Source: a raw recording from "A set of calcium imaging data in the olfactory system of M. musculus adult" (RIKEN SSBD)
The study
The authors use in vivo two-photon GCaMP imaging at several levels of the adult mouse olfactory system (sensory neurons, their terminals, mitral/tufted cells) to compare activity during nasal airflow and during odors.

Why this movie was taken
It is one of a series repeating airflow at several rates (at least 50, 100, 200 and 300, probably mL/min) in the same field; this is rate 100, field anterior1, trial 4. It was not chosen for what it shows and may be uneventful. Filmed are olfactory sensory neuron axon terminals in olfactory bulb glomeruli; GCaMP (variant not recorded) brightens when calcium rises. Both panels show the same 509 x 509 µm field, 1.99 µm per pixel. Left: fluorescence, lightly smoothed. Right: dF/F against the mean of 0-9 s: black no change, red +12%, yellow +32%, white +60% or more, blue -10%, cyan -20%. 104 frames, 0.429 s apart, 0.0 to 44.2 s, 3-frame running mean. Stimulus times are not recorded; onset near 13 s is only inferred from sampled trials of the series, and the end is unknown. No motion or bleaching correction; detector offset not subtracted. Single sniffs cannot be resolved; fast flicker or banding may be aliasing.

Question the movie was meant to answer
Does calcium in these terminals change during nasal airflow at this rate, and if so where and when?

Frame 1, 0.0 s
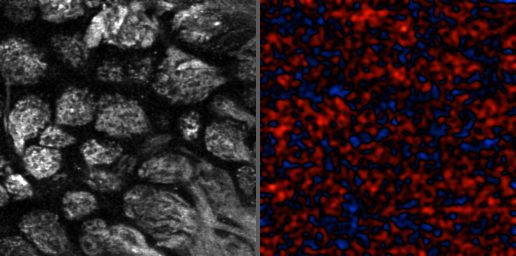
The axons of olfactory sensory neurons end here in the glomeruli of the olfactory bulb. Each glomerulus is a ball of terminals, generally from neurons sharing one odorant receptor, so neighbouring glomeruli report different receptor channels. Their GCaMP shows about two dozen rounded, finely textured neuropils. The dark gaps between them probably hold juxtaglomerular cells, which lack the sensor. Toward one corner, axon bundles of the nerve layer sweep in and fray into strands as they enter glomeruli.

When spikes arrive from the nose, voltage-gated channels admit calcium into the terminals, which triggers glutamate release onto mitral, tufted and periglomerular cells; GABA and dopamine from local interneurons can restrain that entry. In other work, many sensory neurons also respond to air pressure itself, apparently through the odorant transduction cascade. This trial asks whether airflow alone raises terminal calcium, and in which glomeruli.

For now the terminals appear to be at rest. Resting fluorescence differs among glomeruli, but this may reflect sensor level, axon density or focal depth as much as calcium. The dF/F map is a weak speckle of rises and falls that ignores glomerular borders, as expected from noise; its slight positive bias is too diffuse to call a response.

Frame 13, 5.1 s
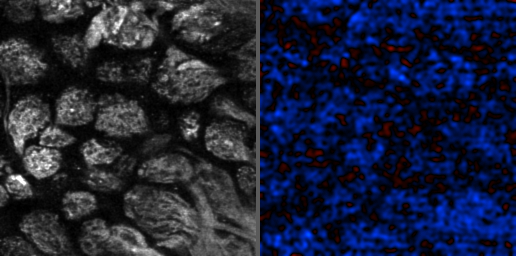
The terminals still show no glomerulus-specific calcium signal, which fits a resting period before the airflow, whose inferred onset is near 13 s. dF/F hovers slightly above baseline until about 3.4 s, then slips below it by 4.3 s and further by 5.1 s, mostly by less than 10%. The dip spreads across glomeruli, the gaps between them and the incoming axon bundles, without outlining any receptor channel.

Less sensory neuron firing could lower terminal calcium, for instance if breathing drew less air across the epithelium, but that should spare the gaps, apart from out-of-focus light. A shared cause is more likely, such as a small focus shift, a blood-volume change absorbing light or laser drift; the frames cannot separate these. Because the baseline averages 0–9 s, this dip also helps explain the earlier positive bias: the first seconds are simply above a mean that includes these dimmer ones.

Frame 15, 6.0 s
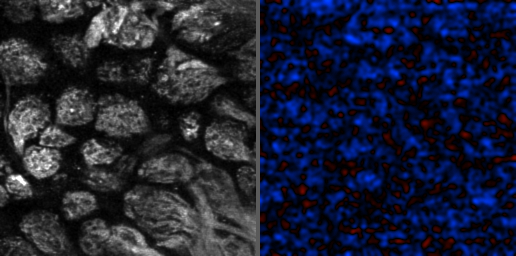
The terminals remain at rest: no glomerulus gains or loses calcium as a unit between 5.1 and 6.0 s. The shallow dip persists but eases a little, most clearly over the incoming axon bundles and the fibrous glomerulus beside them, where dF/F had been most evenly below baseline. What remains is a patchwork of small rises and falls that crosses glomerular borders and the gaps between them.

A change in sensory neuron firing should follow receptor identity, or at least favour terminal-rich neuropil over the gaps, and this does neither. The partial recovery argues against bleaching alone, and fits a slow fluctuation in focus, blood volume or laser power better, though it is near the noise and the running mean makes these frames share data. The glomeruli keep their outlines and texture, so any tissue movement must be small. This stretch mainly shows how far the signal wanders without an evident response.

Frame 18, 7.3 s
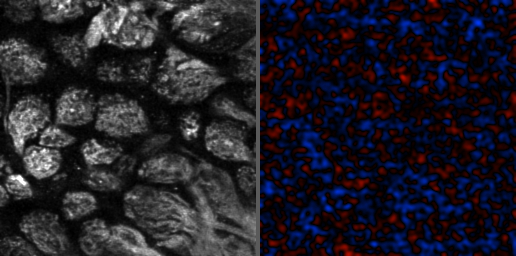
The terminals recover most of the way from the shallow dip without any glomerulus switching on, so they still look at rest. Between 6.0 and 6.9 s, dF/F climbs back until small rises and falls nearly balance, and at 7.3 s it is only about half a percent below baseline on average. The recovery includes terminal-rich neuropil and the gaps between glomeruli, with no receptor channel standing out.

A dip lasting about three seconds and then reversing rules out bleaching as its main cause. Slow changes in focus, blood volume or laser power remain likelier than a shared change in sensory neuron firing. Faint bands at 6.9 s cross glomeruli and gaps alike, which suggests brief movement or brightness changes during line scanning, not calcium.

One small spot rises from 6.4 s, peaks near 6.9 s and fades by 7.3 s, in the dim border between two glomeruli. The running mean can stretch one noisy frame that long, and low baseline light there inflates dF/F, so it is poor evidence for terminal calcium entry.

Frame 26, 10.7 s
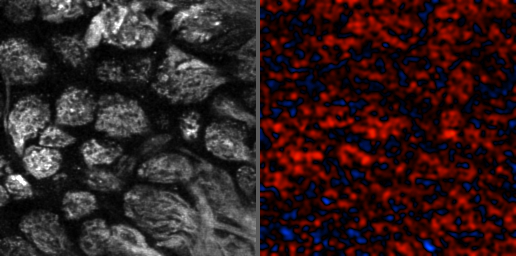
The terminals may be starting a weak calcium rise, but it is not yet separable from shared drift. dF/F is still slightly negative at 7.7 s, roughly balanced by 8.6 s, and mostly positive by 10.3 and 10.7 s, generally by about 10% or less.

The gain reaches gaps and axon bundles as well as neuropil, as earlier fluctuations did, but some of it now coincides with terminals: the small compact glomerulus, and parts of several mid-field glomeruli. Calcium entering one receptor channel should raise its whole neuropil, whereas these patches form horizontal bands that cut across glomeruli and spill between them, which fits slight movement or brightness change during scanning better. The last two frames share data, so their agreement is weak confirmation.

The rise precedes the inferred airflow onset, though that time is uncertain. Altered breathing could also raise sensory neuron firing; persistence within whole glomeruli would support calcium.

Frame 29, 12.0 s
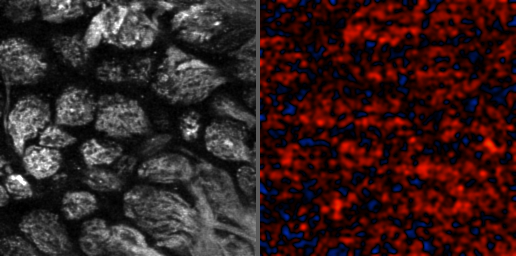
The terminals now give the first hints of calcium rising by glomerulus, but the rises are too weak and too widely shared to call a response. Around 11.2–11.6 s, dF/F patches roughly fit the round and irregular glomeruli at mid-field, and at 11.6 s one follows the curved edge of the large glomerulus with several bright strands. By 12.0 s the round glomerulus has lost about half its gain, whereas the irregular one and the small compact one I flagged earlier keep a mean rise of about 4–6%, against about 2% for the field.

The oval glomerulus beside the axon bundles holds a similar rise from 11.2 s, but the signal spills onto the neighbouring axons. A spot inside another glomerulus also persists and looks like local calcium entry more than displacement, since the tissue has moved by only a fraction of a micrometre.

The weak overall elevation is not one noisy frame, because the averages at 10.7 and 12.0 s share no data. Gaps still brighten too, so shared drift probably dominates; weak, uneven spontaneous or breathing-linked input remains possible.

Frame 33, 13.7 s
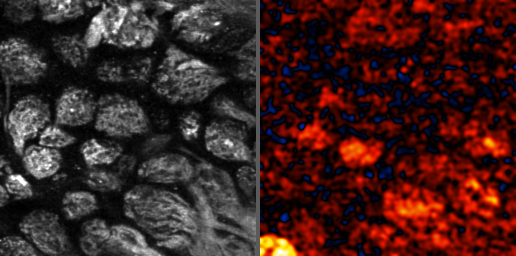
A subset of sensory neuron terminals now shows a clear calcium rise, the first in this movie that follows glomerular borders. The diffuse elevation fades by 12.4–12.9 s. At 13.3 s the corner glomerulus rises abruptly and the large fibrous one beside the axon bundles begins to. By 13.7 s the corner one exceeds about 30% dF/F, and the fibrous and irregular mid-field glomeruli fill in more weakly, with partial rises in a few others and in tissue beside the bundles.

The large round mid-field glomerulus and most gaps stay near baseline, so shared focus or laser drift cannot explain this. Spikes are probably admitting calcium in selected receptor channels. The timing matches the inferred airflow onset, but mechanical drive and odor traces in the air remain indistinguishable.

The corner's lead may only reflect its stronger signal, scan order and the running mean. The oval glomerulus flagged earlier stays weak, so its hint was probably drift; the persistent spot now sits within a broader rise.

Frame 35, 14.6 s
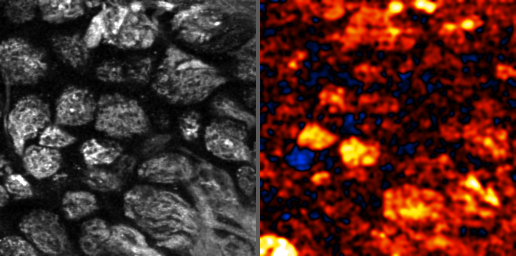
The sensory neuron response is strengthening and now goes in both directions. Calcium reaches its highest level in the corner glomerulus, at or above 60% dF/F in much of it, and keeps climbing in the irregular mid-field one. The wedge-shaped glomerulus, only patchily raised at 13.7 s, fills to its borders by 14.2 s and approaches 30%. Terminals at the field's far edge join from 14.2 s and brighten to the corner glomerulus's range in compact patches by 14.6 s. The fibrous glomerulus rises less, and tissue among the axon bundles lights up in bright streaks. This continued build-up suggests sustained or repeated spiking, though GCaMP kinetics and the running mean also slow the apparent rise.

The round glomerulus touching the wedge-shaped one instead drops from 14.2 s, to about 5% below baseline by 14.6 s and nearly 10% in places. Opposite changes on either side of one border argue against focus or laser drift, and its fairly uniform fill argues against a lateral shift. Its terminals are probably losing resting calcium, through reduced spontaneous firing, inhibition of its receptor or GABA/dopamine-mediated presynaptic inhibition. Terminal imaging alone cannot separate these.

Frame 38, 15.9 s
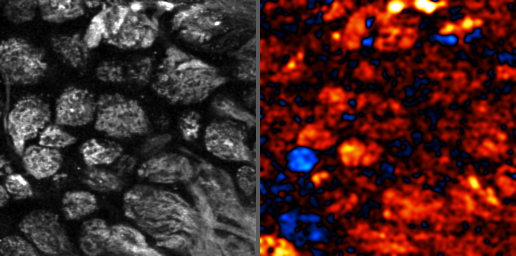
Most excited terminals are already past their peak, while the suppressed ones keep losing signal. From 15.0 s calcium falls in the wedge-shaped, irregular, fibrous and corner glomeruli together, though all remain above baseline. Sensory neuron firing has probably eased, most simply through adaptation of transduction; weaker airflow is the alternative. Presynaptic inhibition could add to this, and GCaMP lags the calcium. The patches at the far edge peak later, near 15.4 s, so receptor channels differ in how long they hold their drive.

The round glomerulus deepens steadily, to about 12% below baseline by 15.9 s and 16% in places, still uniform and bordered by its own edge. Its suppression therefore does not simply track its neighbour's excitation. In other work GABA_B inhibition of these terminals is largely confined within a glomerulus (PMC7335155), so reduced firing is the easier explanation, although dopaminergic short-axon cells do connect glomeruli (PMC7304284). From 15.4 s the large glomerulus beside the corner one also dips, but only in patches, so whether it is suppressed as a unit is uncertain.

Small dips now appear beside the far-edge rises. Lateral movement is too small to produce changes this large, so neighbouring terminals or axon groups there probably respond in opposite directions; a focus shift remains possible.

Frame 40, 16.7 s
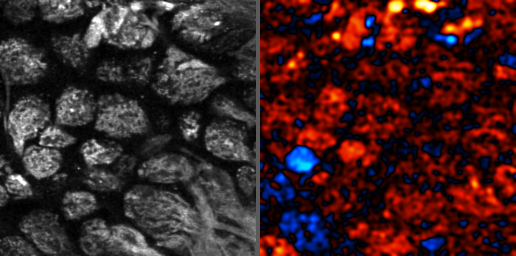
Excitation keeps draining from the sensory neuron terminals while suppression spreads to more glomeruli. Calcium falls steadily in the corner, irregular, fibrous and wedge-shaped glomeruli, though most stay above baseline. The spots among the axon bundles fade with them, which fits a shared decline in spiking better than a fixed displacement. Adaptation or ending airflow could cause this.

The round glomerulus stays low, reaching 20% below baseline in places. The large glomerulus beside the corner one, only patchy before, now dips across more of its neuropil, and the small bright glomerulus near the field's edge follows more weakly. A compact patch at the edge of the fibrous glomerulus reverses outright, from a rise near 18% at the peak to a dip, so at least one group of terminals is excited first and suppressed afterwards. Excited neighbours remain positive, so a regional focus shift is an incomplete explanation.

Suppression therefore develops later and is outlasting the peak of excitation. Slow presynaptic inhibition would fit, as would lower firing after adaptation, or airflow diluting a background odor that had kept these receptors active; all are guesses. The far-edge rises are also beginning to decline, as calcium signals should.

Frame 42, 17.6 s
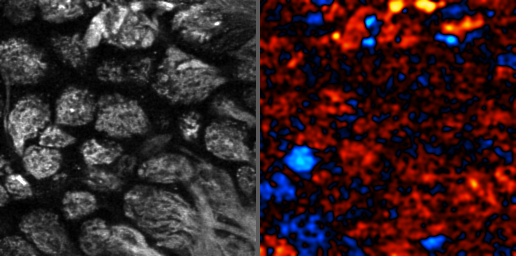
Most excited terminals are nearly back to rest, while the suppressed ones separate into different time courses. Between 16.7 and 17.6 s the irregular and wedge-shaped glomeruli lose much of their remaining calcium signal and begin to blend into the weak positive background. The corner glomerulus keeps a small rise of about 10%. This fits spiking that has greatly eased, with calcium extrusion and GCaMP decay setting the tail.

The round glomerulus holds about 16% below baseline across its core, apparently at a plateau. The small bright glomerulus near the edge fills in more evenly, whereas dips in the large one beside the corner break into patches, perhaps an early recovery. Such differences favour receptor- or glomerulus-specific control over one regional drift, though the running mean makes these frames share data. Suppression outlasting excitation suggests ongoing loss of tonic drive or slow presynaptic inhibition, but cannot show whether airflow continues.

The patches at the far edge also decay, from 60% or more to roughly 25–35%, but stay far higher than the mid-field glomeruli. Their terminals probably keep receiving drive, which argues for airflow still acting on some receptor channels.

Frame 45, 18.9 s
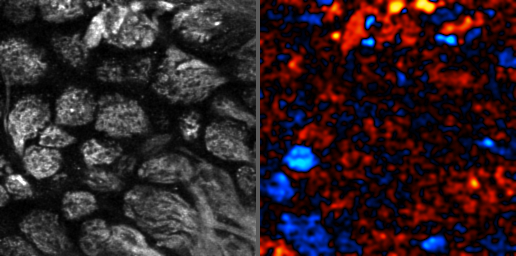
Excitation has nearly gone from the mid-field terminals, while suppression holds and looks more coherent. The irregular glomerulus loses its last distinct rise by about 18.5 s, and the weak positive background thins across neuropil and gaps, so some of that late "tail" was probably shared drift. The corner glomerulus keeps a rise of about 10%, the far-edge patches keep about 25–35%, and one spot among the axon bundles stays near 12%. These channels evidently adapt less completely, and their sensory neurons are probably still firing above rest.

The round glomerulus stays about 16% below baseline across its core. The small bright one deepens slightly, and the large one beside the corner fills in again, so its patchiness at 17.6 s was noise, not early recovery. About four seconds of whole-glomerulus loss, outlasting the main excitation, fits reduced tonic firing or sustained presynaptic inhibition; a depth-dependent focus effect is not fully excluded.

A patch inside a glomerulus on the far side, raised by about 20% at the peak, is now near 10% below baseline. With the patch at the fibrous glomerulus's edge, it is a second group of terminals that reverses from excitation to suppression, although it fills only part of its glomerulus.

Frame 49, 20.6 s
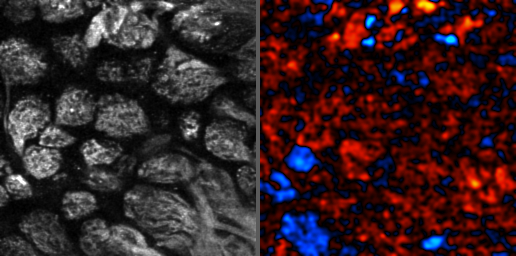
The suppressed terminals are beginning to diverge: the round glomerulus regains some signal, easing from about 16% to about 13% below baseline across its core, while the large one beside the corner holds its dip and fills in more evenly by 20.6 s. Slight positive drift across neuropil and gaps from 19.7 s may contribute to the round one's recovery, but cannot explain the large one's persistence. Tonic firing or release from presynaptic inhibition may therefore return at different times in different receptor channels. The patch at the fibrous glomerulus's edge keeps deepening, to about 14% below baseline.

The small bright glomerulus now dips mainly around a notch in its core, which partial recovery would explain.

The corner glomerulus shrinks to a remnant only slightly above the shared elevation by 20.6 s, while the far-edge patches stay clearly raised. The irregular mid-field glomerulus rises weakly again by 20.6 s, but the patch extends toward the glomerulus below and sits on the shared elevation, so renewed spiking is unproven. The partial far-side dip largely fades, so suppression there is weaker and less steady.

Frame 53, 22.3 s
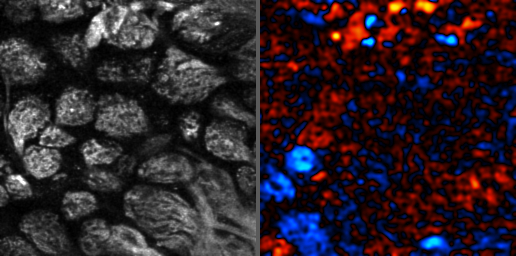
The sensory neuron terminals show a second, weaker bout of opposing responses. From about 21.4 s the corner glomerulus rises again, to about 10% dF/F on average and roughly 20% in places. The wedge-shaped glomerulus also holds a weak rise as the shared elevation fades around it, so drift alone cannot explain either signal. The far-edge patches remain raised throughout, so some receptor channels are probably still driven by continuing airflow or breathing, with the corner one waxing and waning.

The round glomerulus deepens again, to about 15% below baseline with a spared spot inside. Its earlier recovery was therefore brief or largely lifted by the shared drift. The small bright glomerulus dips more fully around its core, while the large one beside the corner stays suppressed without clearly deepening. The patch at the fibrous glomerulus's edge reaches about 16% below baseline. Reduced tonic firing or presynaptic inhibition is evidently still in force.

The irregular glomerulus loses most of its rise along with the background, so that was probably not renewed spiking. A small strand beside the round glomerulus, which rose by about 30% during the first response, brightens again to about 12%; it is probably a thin group of responding axons or terminals.

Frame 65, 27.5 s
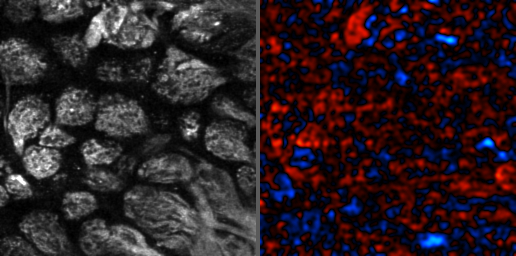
The second bout peaks briefly, then excitation and suppression both lift from the sensory neuron terminals, probably because the airflow ends. The corner glomerulus falls to baseline between 22.3 and 24.5 s, and the far-edge patches fall to near rest between about 24 and 26 s. In trials of this field at rates 200 and 300, excited glomeruli hold a plateau and drop together at about 23–25 s, which suggests that airflow lasts about ten seconds, though its timing is not recorded. The wedge-shaped glomerulus, in contrast, rises to about 10% dF/F at 23.2–24.0 s, filling to its borders, then fades unevenly. Part of the irregular one rises weakly and merges into a banded elevation by 24.9 s.

The round glomerulus stays near 15% below baseline until about 23 s, then recovers over about four seconds to a patchy dip of about 5%. The small bright and large ones also weaken, mainly from 25 s. Shared drift helps, but their larger change suggests tonic firing returning or presynaptic inhibition waning once the stimulus stops.

The compact patch at the fibrous glomerulus's edge stays lowest, near 16% below baseline until 25–26 s, and has only begun to recover by 27.5 s, so its terminals regain calcium more slowly than the others.

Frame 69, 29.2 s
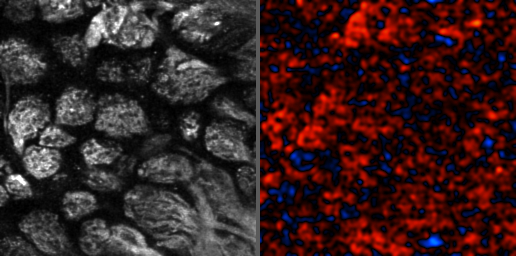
The suppressed sensory neuron terminals keep returning to baseline, but at different rates. The large glomerulus beside the corner one loses its coherent dip by about 28.3–28.8 s, and the small bright one's dip shrinks to patches. The round glomerulus lags slightly: a shallow dip of about 4% still fills it at 28.3–28.8 s, then weakens and breaks up by 29.2 s. The patch at the fibrous glomerulus's edge lags most, still about 8% below baseline.

A shared elevation of about 2% builds meanwhile across neuropil, gaps and axon bundles, so drift could produce part of the apparent recovery. That makes the terminals still below baseline the better evidence, suggesting that these receptor channels still have reduced tonic firing or presynaptic inhibition.

The wedge-shaped glomerulus again fills to its borders at 28.8–29.2 s, to about 6%, slightly above this background, so weak drive may continue there, whereas the corner one stays near rest. The far-edge patches that had dipped return to or above baseline, as the suppressed glomeruli do, which again fits recovering calcium better than a fixed displacement.

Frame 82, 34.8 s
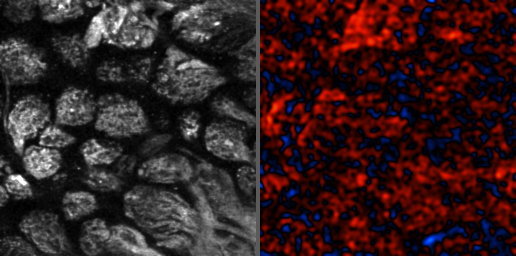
The last suppressed sensory neuron terminals return toward baseline, so the field approaches rest on a slightly raised background. The round glomerulus holds only a broken dip of a few percent at 30.0 s, which no longer outlines the glomerulus by 34.8 s. The compact patch at the fibrous glomerulus's edge is slowest, shrinking from about 8% to about 4% below baseline. Their receptor channels are probably regaining tonic firing or escaping presynaptic inhibition, later than the other suppressed channels.

The wedge-shaped glomerulus stays weakly raised, by about 6–8%, until about 33.0 s, then thins to a streak along one border by 34.8 s, so any remaining drive has become too small to resolve. The signals fade slowly and without a shared step, as expected for recovery after a stimulus.

The shared elevation of about 2% persists across neuropil and gaps. One compartment of the strand-rich glomerulus near the far edge stays about 10% above baseline without decay. Lateral movement is too small to explain that easily, but a slow focus change and lasting calcium both remain possible. A late edge-hugging rise beside a dip in the wedge's upper neighbour is similarly unresolved.

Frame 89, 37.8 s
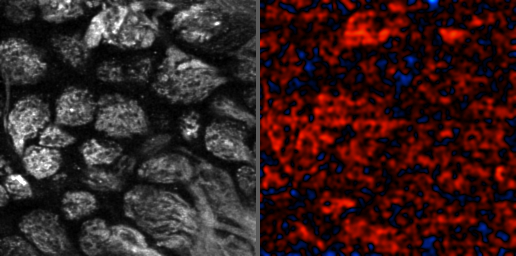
The sensory neuron terminals are not fully quiet: the wedge-shaped glomerulus rises again, still weakly. Its signal is confined to one border at 34.8–35.6 s, fills the neuropil at 36.5–37.3 s to about 7–8% dF/F, with spots near 12%, then starts to break up at 37.8 s. The same glomerulus filled in earlier bouts, so this receptor channel may still receive intermittent drive, perhaps spontaneous firing or breathing. The round glomerulus touching it shows a faint, patchy dip around 36.0 s, largely gone by 37.8 s, too weak to prove renewed suppression.

Two neighbours above the wedge rise with it, but by 37.8 s that elevation spreads in bands across borders, so drift or scanning artifact contributes. A small glomerulus farther down brightens from 36.9 s, mostly in its upper part, and needs confirmation.

In the small bright glomerulus, a rise beside a dip could be a small focus change or uneven calcium. Near the far edge, a patch that was suppressed earlier now grows above baseline, which fits a slow rebound in its terminals. Weak, recurring signals this late are more likely ongoing activity than airflow.

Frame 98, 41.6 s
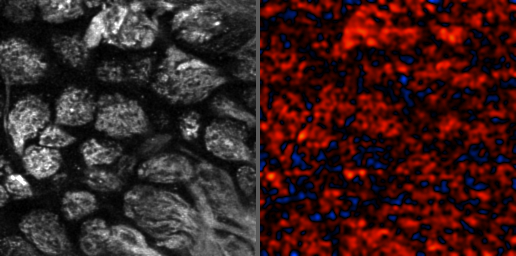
The sensory neuron terminals show only weak, uneven signals late in the trial, and the clearest is now in the large strand-rich glomerulus near the far edge. Its rise spreads across much of the neuropil by 39.1–39.5 s, to about 8–9% dF/F on average and 16% in places, then shrinks slightly but persists at 41.6 s. This broad fill makes slow calcium entry plausible, although its steady base may still reflect a focus shift.

The small glomerulus farther down peaks near 38.6 s, at about 10%, and largely fades by 40.3 s, perhaps a brief burst of spiking in one receptor channel, but it never fills evenly.

The wedge-shaped glomerulus loses its latest rise by about 40 s and then regains about 7% by 41.2–41.6 s, strongest at its tip and lower border, above a dip in only the upper part of the round glomerulus. Alternating bands of rise and dip cross nearby glomeruli and gaps too, fitting slight movement during scanning better than renewed opposing responses.

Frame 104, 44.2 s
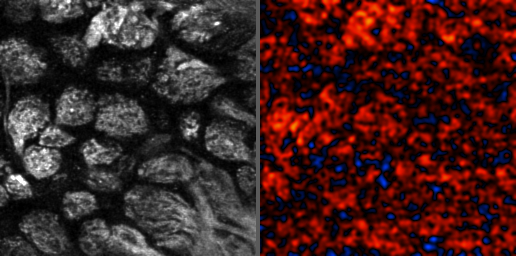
The movie ends with sensory neuron terminals near rest, apart from weak activity in a few glomeruli. The large glomerulus touching the wedge-shaped one brightens most: from 43.3 s its neuropil fills unevenly to about 10% dF/F on average and nearly 20% in places, still rising at 44.2 s. The wedge itself fades to about 4–5%, apart from its tip beside that neighbour. This could be intermittent spiking in the neighbour's receptor channel, but a single late rise in a drifting field is weak evidence. The round glomerulus shows no suppression, so its dip at 41.6 s was probably noise or scanning movement.

The strand-rich glomerulus stays raised by about 8%, strongest in one part, so slow calcium entry and focus shift remain unresolved.

Overall, calcium changed in selected receptor channels: excitation from about 13.3 s, peaking within about two seconds and lasting to about 24–26 s in the corner and far-edge terminals, and suppression from about 14.2 s, lasting many seconds. The timing fits the inferred airflow, but without stimulus records it cannot prove the cause, separate mechanical drive from odor traces, or distinguish reduced firing from presynaptic inhibition.

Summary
Olfactory sensory neurons send axons from the nose to bulb glomeruli, generally one odorant receptor per glomerulus. Spikes admit calcium into their terminals, driving glutamate release, while local GABA and dopamine can restrain that entry; GCaMP reports the calcium. Until about 13 s the terminals show only weak fluctuations that mostly ignore glomerular borders. From 13.3 s calcium rises in a subset: the corner glomerulus and patches at the far edge most (60% dF/F or more in places), plus the irregular and wedge-shaped ones (near 30%) and the fibrous one. Most peak by about 15 s and largely decay by 18–19 s, but the far-edge terminals stay raised until about 24–26 s, and the corner one, with a dip near 20.6 s, until about 24 s. From 14.2 s the round glomerulus loses signal, to about 15% below baseline; the large one beside the corner and the small bright one follow. Two patches, at the fibrous glomerulus's edge and in a far-side glomerulus, are first excited and then suppressed. Suppression lifts mainly after 23 s, last in the patch at the fibrous edge, by about 37 s. The wedge-shaped glomerulus still rises weakly near 29–33, 37 and 41 s, above a slightly raised, drifting background.

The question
Yes, calcium changes, and selectively: compare 12.0 s, with no lasting glomerular pattern, with 13.7–14.6 s, when several glomeruli rise and the round one begins to fall. The frames at 15.9–18.9 s show excitation fading while suppression holds; those at 22.3–27.5 s show the remaining excitation ending and suppression lifting. Opposite changes in touching glomeruli argue against shared drift, and lateral movement stays below about 0.4 µm. Three other trials examined in this field, two at rate 100 and one at 50, repeat the same main onset and map, so the response is tied to the trial. At rates 200 and 300 excited glomeruli hold a plateau and drop at about 23–25 s, so airflow probably lasts about ten seconds from 13 s. Without recorded stimulus times or a no-airflow trial, cause is still inferred, and pressure cannot be separated from odor traces.

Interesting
1. *Delayed, selective suppression.* Three glomeruli dim after excitation begins and stay low for about ten seconds; the round one dims in every trial checked and more deeply at higher rates. Tonic firing may fall: sensory neurons fire spontaneously and drive resting glomerular activity (PMC13116878). Presynaptic inhibition may act instead, although its GABA_B form is thought largely intraglomerular (PMC7335155). I am confident of the dimming, unsure of mechanism. Test with GABA_B and D2 blockers, and by imaging sensory neuron somata.

2. *Excitation that turns into suppression.* The patch at the fibrous glomerulus's edge rises about 18%, then falls to about 16–20% below baseline. It does so at rates 50 and 100, yet at rate 300 it stays excited throughout. Stronger drive may outweigh adaptation or inhibition. Confidence is moderate to high for the reversal, low for the cause. Test with graded flow and the same blockers.

3. *Recurring wedge-shaped rises.* After its first response, this glomerulus fills again near 23–24, 29–33, 37 and 41 s, by about 6–10%. In other trials it also wanders late, without fixed times, so spontaneous or breathing-linked firing is likelier than airflow. Confidence is low to moderate: aliasing or drift could contribute. Test with faster imaging, recorded respiration and no-airflow controls.

